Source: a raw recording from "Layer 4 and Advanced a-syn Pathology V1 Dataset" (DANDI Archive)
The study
Mouse primary visual cortex (V1) was injected with alpha-synuclein preformed fibrils, which seed Lewy-like aggregates, and neuronal calcium was imaged in vivo months later: in Scnn1a-Cre:GCaMP8s mice at 3-6 months and in Thy1-jRGECO1a mice at 11-13 months.

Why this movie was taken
It is one of many runs collected to follow V1 activity after injection. This is a spontaneous run (spont01) in live mouse 1001, 5 months after injection; the file does not say whether it got fibrils or was a control. Two-photon imaging of GCaMP8s, mainly in layer 4 excitatory neurons; it brightens when they fire and does not label aggregates. Left: fluorescence. Right: the same field as dF/F against each pixel's 30th percentile in the clip, black 0% to white +85%; fine speckle is noise, embossed edges are tissue motion. The clip is 59.6 s, 150 frames, 0.4 s apart, each averaging 4 raw frames (10 Hz), from raw frames 1970-2569 of 3000, so brief events are blurred. Frames were rigidly aligned (largest shift 3 px) and smoothed; bleaching is uncorrected. Scale not recorded; the picture may be rotated or mirrored.

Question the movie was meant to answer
Which cells, if any, change in calcium signal during a spontaneous run, when, and are changes isolated or shared across the field?

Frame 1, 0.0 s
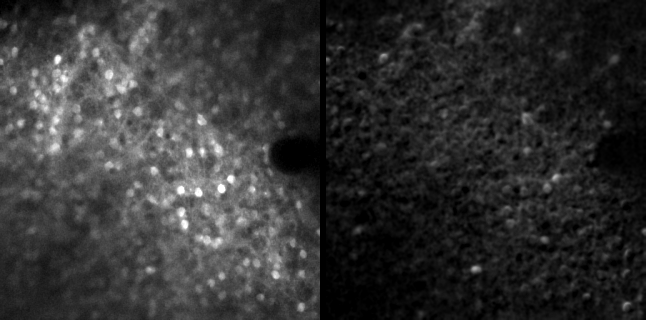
These are excitatory neurons of primary visual cortex, mainly layer 4, the layer that takes the main thalamic visual input and passes it on through dense local connections. When a neuron fires, voltage-gated channels admit calcium, which binds GCaMP8s and brightens the cell until the calcium is pumped out or buffered. Labelled somata are crowded in a broad diagonal band, within a haze of their dendrites and axons (neuropil). The sharp dark disc at one edge of the band is probably a blood vessel, which contains no indicator.

With no stimulus programmed, the run asks whether ongoing activity comes from single cells or from shared network events. Alpha-synuclein aggregates could alter that balance by disturbing synapses or excitability, but this animal's treatment is unknown and aggregates are unlabelled.

At this moment the network is mostly near its own baseline. A few scattered somata are modestly raised in dF/F, including two of the bright neighbouring cells in the band's centre and an isolated cell below the band, while the neuropil shows only weak, speckled signal. Several other bright somata are not raised, so their brightness probably reflects high indicator expression or steady calcium rather than a current burst.

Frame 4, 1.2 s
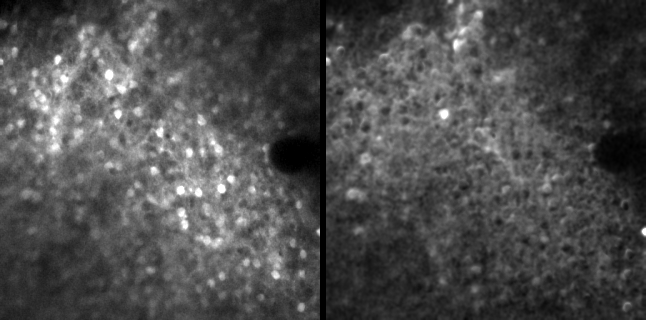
The network is moving from scattered single-cell firing into a shared rise in activity. Over the first 0.8 s, individual neurons light up one after another: a cell at the band's upper end, a small spot with a thin process that is gone one frame later, then a strongly active soma near that first cell. The active cell in the band's centre peaks early and fades.

By 1.2 s, neuropil dF/F has risen across the whole field by a broadly similar fraction inside and outside the band, somewhat more in the band's upper half. A short stretch of neurite, probably a dendrite, stands out near the centre, and one mid-band soma newly fires strongly. Calcium is probably rising in many axons and dendrites at once, as a common thalamic, recurrent or arousal-linked input would produce, but its source is not visible. Crescent-like cell edges show slight tissue movement, so the dark somata in the haze are not safe evidence that those cells stayed silent, and some of the haze may not be neural. Movement would not readily explain the strong single-cell transients.

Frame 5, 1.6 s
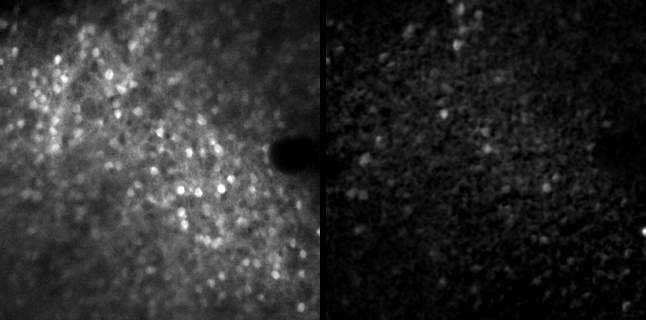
The shared rise ends almost as soon as it began: within 0.4 s neuropil dF/F falls back near baseline across the band and beyond it, while a few somata remain raised. The mid-band neuron is still clearly active but dimmer than at 1.2 s, as expected if its firing has slowed or stopped and calcium is being cleared. Cells at the band's upper end and the isolated ones below it also stay modestly raised, and a soma at the field's edge remains strongly active. The neurite near the centre has faded, leaving a compact spot along its former course.

Thin axons and dendrites probably clear calcium faster than somata because of their high surface-to-volume ratio. In mouse visual cortex, jGCaMP8s loses half its signal in a median of 0.14 s after a stimulus ends [PMC10060165], so a near-complete loss in 0.4 s is possible once a shared input stops. The crescent-like cell edges that accompanied the rise mean that brief tissue movement may also account for part of it. The persistent single-cell signals are safer evidence of firing.

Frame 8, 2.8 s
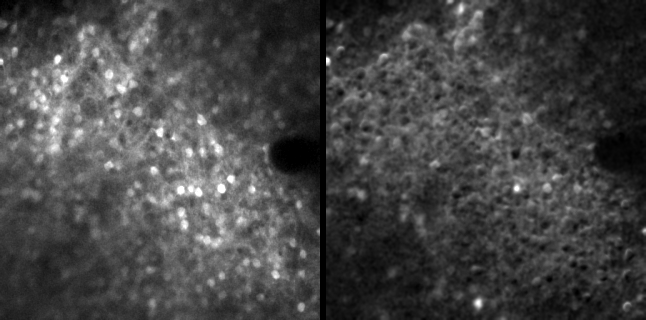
The shared rise returns and this time is sustained: neuropil dF/F begins increasing at 2.0 s, persists, and by 2.8 s is strong across the band and raised beside it. This build-up favours renewed calcium entry into many axons and dendrites, probably from a common input or recurrent activity, over a single brief jolt. Crescent-edged cells show that some movement still contributes.

Somatic firing remains sparse and staggered within it. The mid-band neuron from before fades into the haze as its calcium clears, and the field-edge soma dims. A cell on the band's vessel side rises at 2.4 s and then holds. One below the band strengthens stepwise to 2.8 s, when a previously dim soma between two steadily bright neighbours lights up sharply. Those neighbours barely change, so selective firing is the likeliest reading, although a small focal shift could help reveal so small a cell. Most other somata stay as dark holes, which the movement makes hard to interpret.

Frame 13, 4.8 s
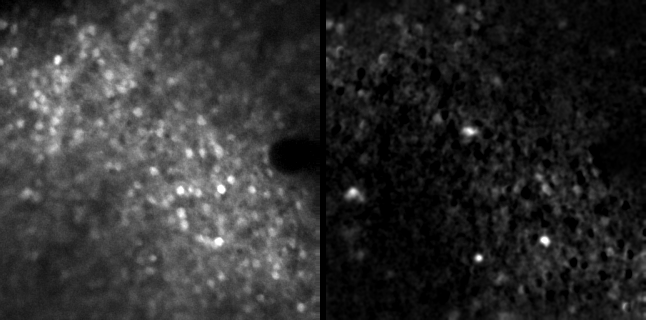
The shared rise peaks at 3.2 s, halves within 0.4 s, rebounds weakly at 4.4 s and is low by 4.8 s, leaving sparse firing that passes from cell to cell. At the peak, two somata in the band's upper half flare and fade over the next second. The neuron between the two steady neighbours stays active to about 4.4 s, then drops away. As the haze subsides, other cells take over: one outside the band rises from 3.6 s and peaks around 4.0-4.4 s, one in the band's centre jumps at 4.4 s, and a lower-band soma and a small cell beneath it are bright by 4.8 s. Their separation in time and space suggests individual drive, perhaps local recurrent input, without one shared trigger.

Many normally visible somata are now sharp holes below baseline, and the tissue blurs at 4.4 s, so the focal plane has probably shifted. The shift lasts to the end of this interval, so it may exaggerate the neuropil's fall and help bring some newly bright cells into view.

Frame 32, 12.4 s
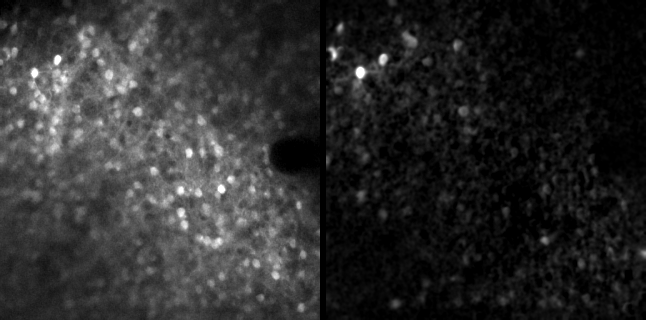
The network goes through further shared rises and then quiets into local firing at the band's upper end. Neuropil dF/F peaks at 6.0 s, weakens to 6.8 s, peaks again at 8.0 s and is gone by 9.6 s, with a brief weaker rise at 10.8 s. The dark somatic holes were already present at 4.8 s with little haze, so the focal shift alone does not easily explain the rises; calcium probably entered many axons and dendrites. The holes vanish with the haze and cell outlines sharpen, so the tissue has probably returned to its usual plane, exaggerating the fall. Arousal or movement of the animal could drive both, but neither was recorded here.

Individual neurons fire repeatedly. The cell between the steady neighbours reactivates by 5.6 s, strengthens at 7.2 s and is quiet by 8.8 s; one of those neighbours brightens sharply at 8.0 s and is back near its surroundings by 8.8 s. The lower-band soma flares again at 8.0-9.2 s before decaying over several seconds. At the upper end, one soma is bright at 8.8 s; its neighbour joins at 9.2 s, dims, and bursts again at 10.8 and 12.0 s, joined by another nearby, perhaps through shared local input.

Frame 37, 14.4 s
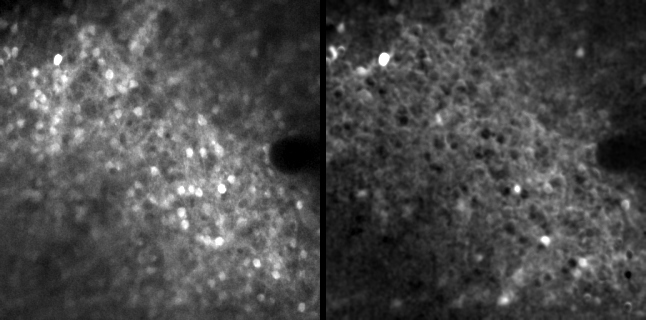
The network goes through two shared rises, with local firing continuing between them. Neuropil dF/F jumps at 12.8 s and vanishes by 13.2 s, quick but possible for clearance of GCaMP8s signal once a shared input stops; a small depth shift may also contribute. It builds again from 14.0 s and is strong across the band and beside it at 14.4 s. The vessel carries too little signal to tell a change in overall brightness from calcium entry, but somata rise less than the neuropil around them, so a simple change in brightness does not explain everything.

Individual neurons follow their own timing. At the upper end, one soma decays steadily, while its neighbour dims until 13.2 s and then fires anew at 14.0 s, before the haze is strong. A lower-band soma flares at 12.8 s and decays over the next second. At 14.4 s the lower-band soma that flared near 8.8 s, the cell that flared at 12.8 s and the cell between the steady neighbours all light up.

That last cell has now joined several shared rises, perhaps through common input. Its neighbours darken here, so focus may help reveal it. Its silence at 12.8 s still favours real firing.

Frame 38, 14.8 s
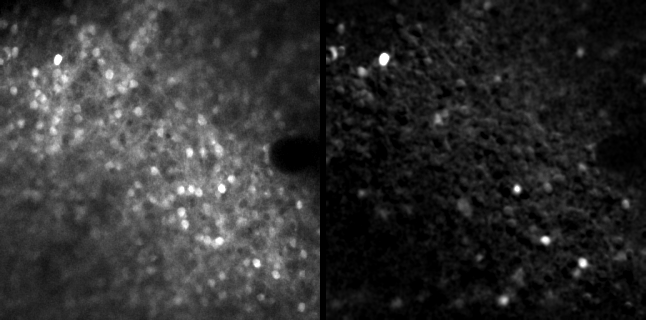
The shared rise collapses within 0.4 s while a handful of neurons stay active. Neuropil dF/F drops sharply across the whole band, yet the embossed texture remains: the small sideways displacement that arrived with the rise is still present. Return from that displacement therefore cannot account for the fall. Clearance of calcium from thin axons and dendrites after a brief shared input is the simpler reading, although the somatic holes also fill in, so a return in depth may add to it.

The neurons do not follow the haze. The cell between the two steady neighbours, the lower-band soma that lit up with it and the strong upper-end soma all remain bright. Another soma farther down the band, which first flared at 12.8 s, brightens further as its surroundings dim, which is best explained by continued or new spiking in that cell. A few others, including one near the vessel side and one below the band, stay modestly raised.

Their persistence strengthens the case that these cells really fired during the rise. It does not show that all are still spiking, because somatic calcium can decay more slowly than neuropil signal.

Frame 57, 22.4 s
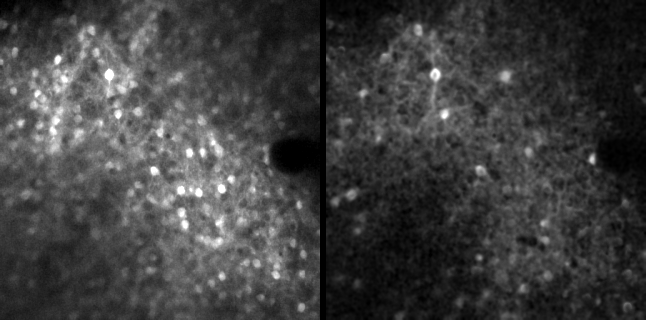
The network passes through several short shared rises, and different neurons burst around each one. After neuropil falls near baseline at 16.0 s it rises again at 17.6, 18.8, 20.0 and 22.0-22.4 s; streaked texture at 20.0 s points to movement there. The strong upper-end soma stays near the display ceiling to 17.6 s, then fades by 20.4 s, far longer than GCaMP8s decay alone would explain, so it probably kept firing. A lower-band soma climbs from 16.8 s, stays near the ceiling from about 17.6 to 20.0 s, then drops.

Other cells take brief turns: a vessel-side soma at 17.6-18.0 s, then at 19.2 s another vessel-side soma together with the cell between the steady neighbours, and a further vessel-side soma at 22.0 s. The 22.0 s rise comes with almost no tissue displacement, which makes real calcium entry into axons and dendrites more likely.

At 22.4 s a previously quiet upper-band soma lights up as a ring, probably because the indicator is largely excluded from the nucleus. A process leaving it, probably a dendrite, brightens too, consistent with backpropagating spikes opening dendritic calcium channels. A soma near the process's far end is also active, but the frames cannot show whether the two are connected.

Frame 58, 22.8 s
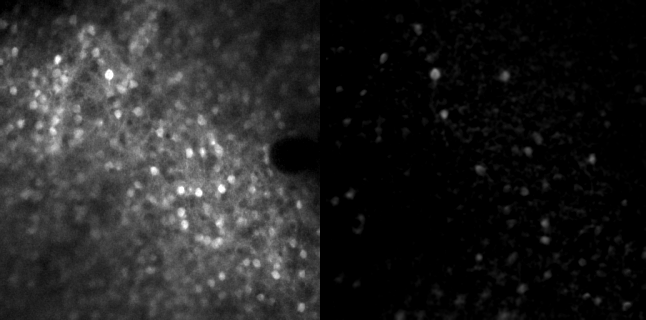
The shared rise collapses within 0.4 s, leaving individual neurons above a network at or near baseline. Neuropil dF/F disappears from most of the band and from the tissue beside it, with only a faint trace toward the vessel and in the lower band. The tissue hardly moves between these frames, so displacement is a weak explanation here. Thin axons and dendrites clearing calcium after a brief shared input fits better, given how quickly jGCaMP8s decays in visual cortex [PMC10060165], though a field-wide change in brightness cannot be excluded.

The upper-band neuron stays the most active, though dimmer, while its process fades to a trace. Faster clearance in a thin dendrite would explain that order, but a small focal change could also hide the process. Its soma is now more evenly filled, so the earlier ring may reflect focal plane or slower nuclear calcium as well as nuclear exclusion of the indicator.

The soma near the process's far end, one toward the vessel and several in the mid-band also persist, all weaker. Lost haze accounts for part of their dimming, and nothing shows clear new firing.

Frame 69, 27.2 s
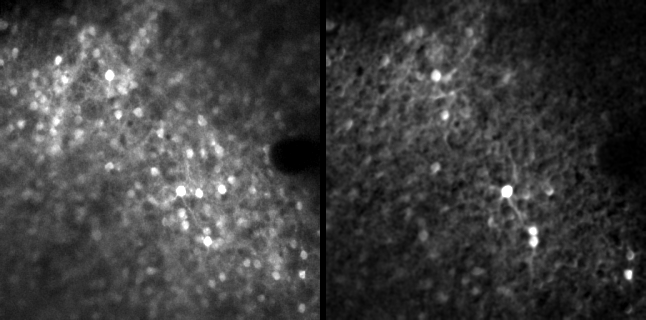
The network passes through several modest rises and then a strong event at 27.2 s in which a few neurons fire hard within a shared rise. Neuropil dF/F rises at 24.0, 24.8 and 25.2 s with returns to baseline between, and is at or below baseline at 26.0 s. At 25.2 s the upper-band neuron and the soma near its process burst together, with the process visible, and both decay through 26.0 s. They brighten again at 27.2 s. Common input could recruit them, though some movement at both times could contribute and a connection remains unproven.

A bright mid-band neuron begins to rise at 26.8 s and reaches very high dF/F at 27.2 s, so its bright resting state did not prevent a response. Processes on opposite sides of it light up, probably dendrites invaded by backpropagating spikes. Two touching somata near the lower process, and another near the field's edge, fire at 27.2 s, one frame after the mid-band neuron began. That order allows local excitation, but common input arriving at slightly different strengths would look the same.

The final neuropil rise comes with some displacement, but resolved neurites support real calcium entry.

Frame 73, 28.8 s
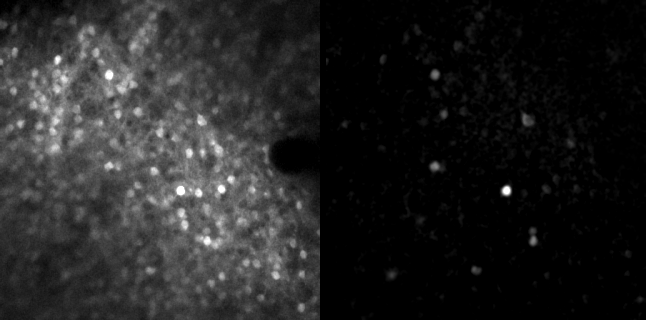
The shared event decays and leaves a second, staggered set of neurons firing. Neuropil dF/F falls steeply by 27.6 s, then more gradually to near baseline at 28.8 s. The tail is longer than GCaMP8s decay would give after one brief volley [PMC10060165], so waning activity in axons and dendrites probably continues. The embossed texture vanishes at 27.6 s, so returning tissue position probably added to the first drop.

The bright mid-band neuron stays at the top of the display range through 28.8 s while its processes fade. Faster clearance in thin dendrites explains the difference, and so long a plateau suggests continued firing, although the ceiling hides any somatic decay. The touching pair and field-edge cell decay stepwise, suggesting that their burst has ended.

At 28.0 s the soma near the upper-band neuron's process fires again, as do cells below the band, against dimming neuropil. A vessel-side soma then emerges from the fading haze by 28.8 s, probably from its own local input. The upper-band neuron shows no matching rebound, which weakens the case that one input drives that pair.

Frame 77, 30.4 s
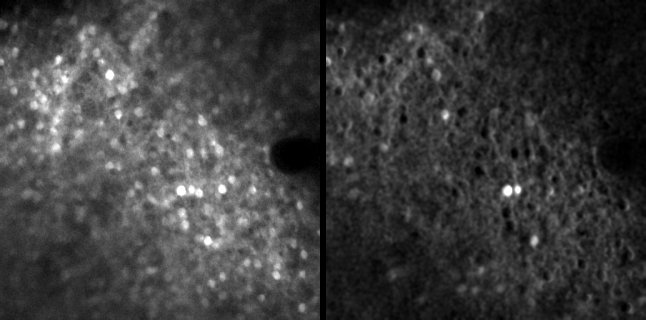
The network settles after the last burst, then enters a new shared rise at 30.4 s in which a few neurons fire selectively. A weaker neuropil rise at 29.2 s is mostly gone by 29.6 s. The vessel-side soma peaks with it and fades by 30.0 s, while a soma below the band declines gradually, as expected if spiking has slowed and calcium is being cleared.

The bright mid-band neuron also drops below the display ceiling by 30.0 s, then rebounds at 30.4 s, evidence of a second burst. The previously quiet cell beside it lights up in the same frame, and an upper-band soma brightens again. This bright neuron is one of the pair I called steady neighbours, so that label no longer holds. Shared input or local excitation could recruit the adjacent cells, but one frame cannot separate these.

Neuropil dF/F is raised across the band, yet many somata become dark holes, so a focal shift probably contributes to the haze and could help reveal the newly lit cell.

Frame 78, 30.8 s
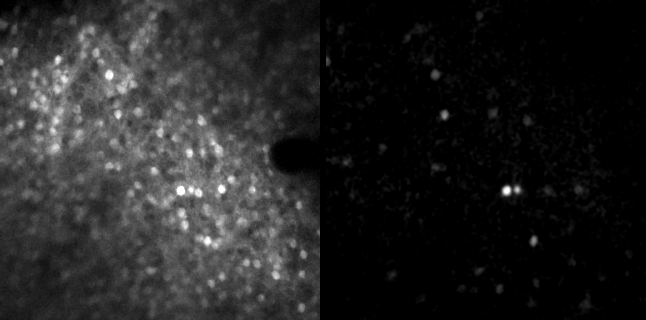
The shared rise collapses within 0.4 s, leaving only a few neurons clearly active. Neuropil dF/F falls to near baseline across the band and the tissue beside it, and the dark somatic holes vanish with it. That pairing suggests the tissue returned toward its usual plane; calcium clearance from thin axons and dendrites may add to the fall, but cannot be separated from it here.

The bright mid-band neuron stays near the display ceiling and the cell beside it remains active, slightly dimmer. Because that cell outlasts both haze and holes, real firing explains it better than the focal shift I offered at 30.4 s. It appears to be the repeatedly active cell between the former steady neighbours; the neighbour on its other side stays near baseline, so recruitment is selective even among adjacent cells.

Two upper-band somata and one lower-band soma also persist, dimmer, as lost haze and slow somatic calcium decay would produce. Nothing shows clear new firing.

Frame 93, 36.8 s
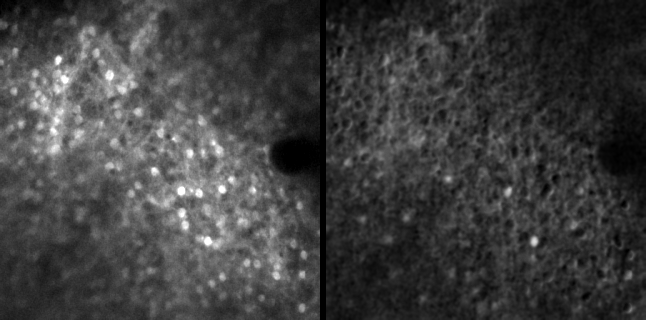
The network falls to its quietest state so far, then fires in small groups through brief shared rises. After a faint haze at 32.0 s, nearly the whole field lies at or below baseline by 32.8 s. Reduced background firing could cause this, though a small depth change or slow loss of indicator signal could too. The bright mid-band neuron has decayed to a trace, as expected after its burst ends.

A broad neuropil rise follows at 33.2 s, with dark somatic holes and slight displacement, and is gone by 33.6 s. The cell beside the bright neuron stands out at 33.6 s, when the haze and holes have cleared, so it probably really fired around that rise; it is silent during the strong haze at 36.8 s, so shared rises do not recruit it reliably. The lower cell of the touching pair fires strongly from 34.4 s and stays near the same level to 36.8 s, longer than one brief burst would usually last.

Neuropil dF/F is raised at 35.2 s, at 36.0 s alongside scattered cells below the band, and most strongly at 36.8 s, with near-baseline frames between. These are separate rises and not one build-up. Embossed cell edges at 36.8 s show that tissue movement contributes to the last.

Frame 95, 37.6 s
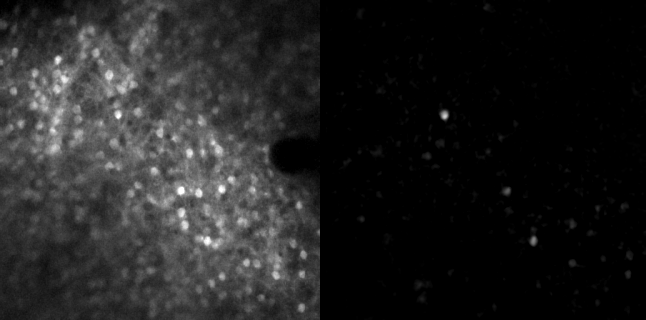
The shared rise dies away in two steps while one upper-band neuron fires on its own. By 37.2 s neuropil dF/F has weakened and the embossed cell edges have mostly smoothed out, so the tissue has probably returned near its usual position. The haze that remains is less easily blamed on displacement, which supports some real calcium entry into axons and dendrites. By 37.6 s nearly all of the field is at or below baseline. Calcium clearance could supply part of this last drop, but its speed and extent leave room for a depth change.

The upper-band soma rises from near its surroundings to strong dF/F at 37.2 s, as the haze falls, and stays clearly active at 37.6 s, slightly dimmer. Nearby somata do not join it, so this is best read as a brief burst driven by its own inputs, perhaps as a late response to the shared rise. The lower-band soma and a bright mid-band soma fade stepwise, consistent with calcium clearance after firing has slowed, and a small cell at the band's edge drops out by 37.2 s.

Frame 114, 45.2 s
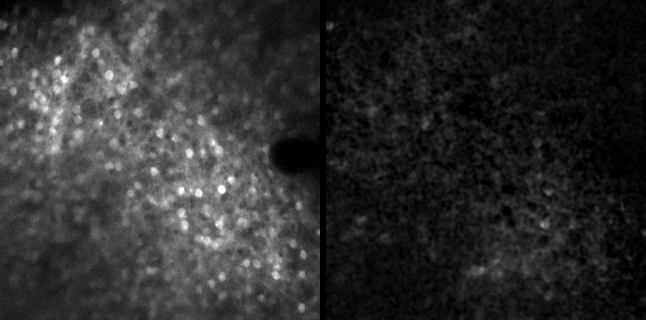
The network goes through repeated shared rises separated by quiet frames, while different neurons take turns firing. Neuropil dF/F is broadly raised at 38.8, 39.6, 41.2-41.6, 43.6 and 45.2 s, and near or below baseline at 40.0, 42.0-42.4 and 44.0-44.8 s. Embossed edges at 39.6, 41.6 and 43.6 s, the strongest rise, implicate tissue movement. The rise at 41.2 s has almost the same size as the one at 41.6 s with the tissue still in place, so it is the best candidate for calcium entry into axons and dendrites. The 45.2 s rise is weaker and favours the lower band.

The lower-band soma fades to 38.0 s, brightens again at 38.4-38.8 s and is still raised at 40.0 s, so it probably fired again. A second lower-band soma and one near the field's edge peak at 39.6 s and remain visible at 40.0 s, after the haze has gone. A cell at the band's lower edge is bright by 41.6 s and fades over several seconds, outlasting the movement. A site just below the band brightens at 38.8 s and again, less clearly, at 45.2 s, perhaps the same cell or close neighbours. One bright mid-band neuron falls below baseline at 45.2 s, through quieter firing or a focal shift.

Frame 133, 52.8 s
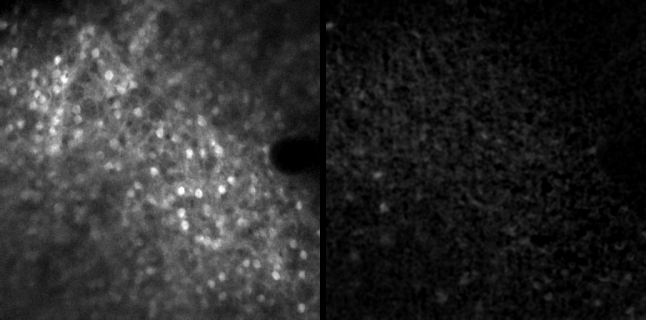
The network keeps alternating between near-silence and brief shared rises, with a local burst in the mid-band at 49.2 s. Neuropil dF/F rises broadly at 46.0 s with little tissue displacement, and a vessel-side neuron lights up with a short process, probably a dendrite. Both soma and process outlast the haze at 46.4 s, so spiking is the best explanation.

By 47.6 s neuropil is raised only at the band's lower end, around an active soma; a lower-edge cell fires at 48.0 s. At 49.2 s a shared rise brings in the bright mid-band neuron, the small cell beside it and a patch of nearby neuropil and cell bodies, while the lower-end soma brightens sharply. Embossed edges show that the tissue moved, but the adjacent pair and the lower-end soma are still raised at 49.6 and 50.0 s as the haze clears, which favours real local firing. The lower-end soma remains visible to 51.6 s.

The field is near silent at 50.0-50.4 s. A second broad rise at 50.8 s, nearly uniform and strongly embossed, has no comparable group of bright somata and may owe much to movement. Activity is low again at 51.6 s, and a faint rise begins at 52.8 s with two somata standing out below the band.

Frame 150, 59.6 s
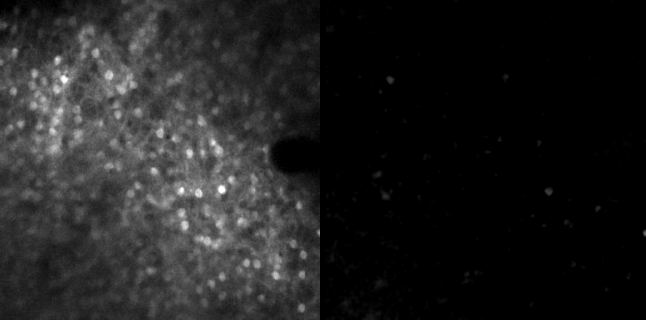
The network keeps cycling between quiet frames and short shared rises to the end of the clip, with small sets of neurons firing in turn. At 53.2 s a rise brings brief brightening of two mid-band cells, but embossed edges appear with it and both cells are gone one frame later, so movement may explain them. A soma outside the band is bright at 53.6 s and fades while neuropil is almost absent. At 54.8 s two vessel-side somata light up together within a broad rise. Both remain visible at 55.2 s after the haze has gone, and one persists beyond 56.0 s, so calcium entry during spiking explains them better than tissue movement.

Neuropil rises weakly in the lower band at 56.0-56.4 s around a soma below it, and broadly at 57.2 s with strong embossing. A last shared rise builds at 58.8-59.2 s. A bright mid-band neuron is raised just before it at 58.4 s and strengthens, and an upper-band soma fires at 59.2 s. Both are still faintly raised at 59.6 s, when the haze has collapsed.

Across the clip, sparse, staggered somatic firing is the firmest finding. Shared rises probably include real activity, but movement obscures how much, and neither pattern reveals this animal's treatment.

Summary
Excitatory neurons, mainly in layer 4 of visual cortex, admit calcium when they spike, and GCaMP8s reports it in somata and in the neuropil of axons and dendrites. With no stimulus programmed, local recurrent, thalamic and arousal-related inputs could all drive them. The network alternated throughout between near-quiet frames and broad, brief neuropil rises (for example 1.2, 3.2, 14.4, 22.0-22.4, 27.2, 36.8, 41.2-41.6, 46.0, 50.8 and 59.2 s). Within and between these, small and changing sets of neurons fired. Upper-end cells took turns at 8.8-14.4 s, and one stayed active to about 18 s. An upper-band neuron and a process, probably its dendrite, lit up at 22.4 s. A bright mid-band neuron burst at 27.2 and 30.4 s and brightened again with its small neighbour at 49.2 s, and a lower-band soma was active repeatedly from 34.4 to 40.0 s. The fluorescence floor falls by about a tenth after the first 10 s, as bleaching could produce, so late frames lie lower against a fixed baseline. Strong somatic transients measured against their own surroundings also become fewer after 30 s, which suggests somewhat less firing, though focal drift could contribute.

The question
The movie answers it partly. It clearly shows that scattered individual neurons change, mostly at staggered times: upper-end somata are strongly active at 12.4 s with little haze, and two upper-band somata stand out at 22.8 s against quiet neuropil. Some recruitment is shared but selective, as at 27.2 s, when several cells and neurites light up around a mid-band neuron that began rising one frame earlier. Field-wide rises also occur, by similar fractions inside and outside the band, but their neural share remains uncertain. Embossed edges and displacement accompany those at 30.4, 36.8, 43.6, 49.2, 50.8 and 57.2 s, while those at 22.0, 41.2 and 46.0 s come with little displacement. Their collapse within 0.4 s does not itself implicate movement, because jGCaMP8s half-decay in mouse visual cortex has a median of 0.14 s [PMC10060165]. Frames 0.4 s apart cannot order near-simultaneous cells. Similar flickering rises occur in another run of this mouse and in two other mice of the dataset. In mice with fibril-seeded pathology, raised spontaneous activity and synchrony were reported in layer 2/3 of somatosensory cortex [PMC8643497], but neither treatment nor pathology can be inferred here.

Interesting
First, neighbouring upper-end somata fired in overlapping turns around 8.8-14.4 s, which could reflect a locally connected group. I am confident in the firing but not the connectivity. Correlations across all 3000 raw frames, against shuffled controls, would test recurrence; holographic stimulation would test connections.

Second, the bright mid-band neuron had high resting fluorescence yet burst strongly at 27.2 and 30.4 s, then recovered. High indicator expression or raised resting calcium could explain its brightness; its response argues against an inert, dying cell. I am moderately sure of this. A co-expressed reference fluorophore or lifetime calcium imaging could separate the explanations, and later phospho-synuclein staining could check for aggregates.

Third, some neuropil rises accompanied tissue displacement and others did not. Arousal or locomotion could drive both, or displacement and fluctuating brightness could create much of the signal; I am unsure which. Pupil and running records, multi-plane imaging and a calcium-insensitive fluorophore would distinguish them.

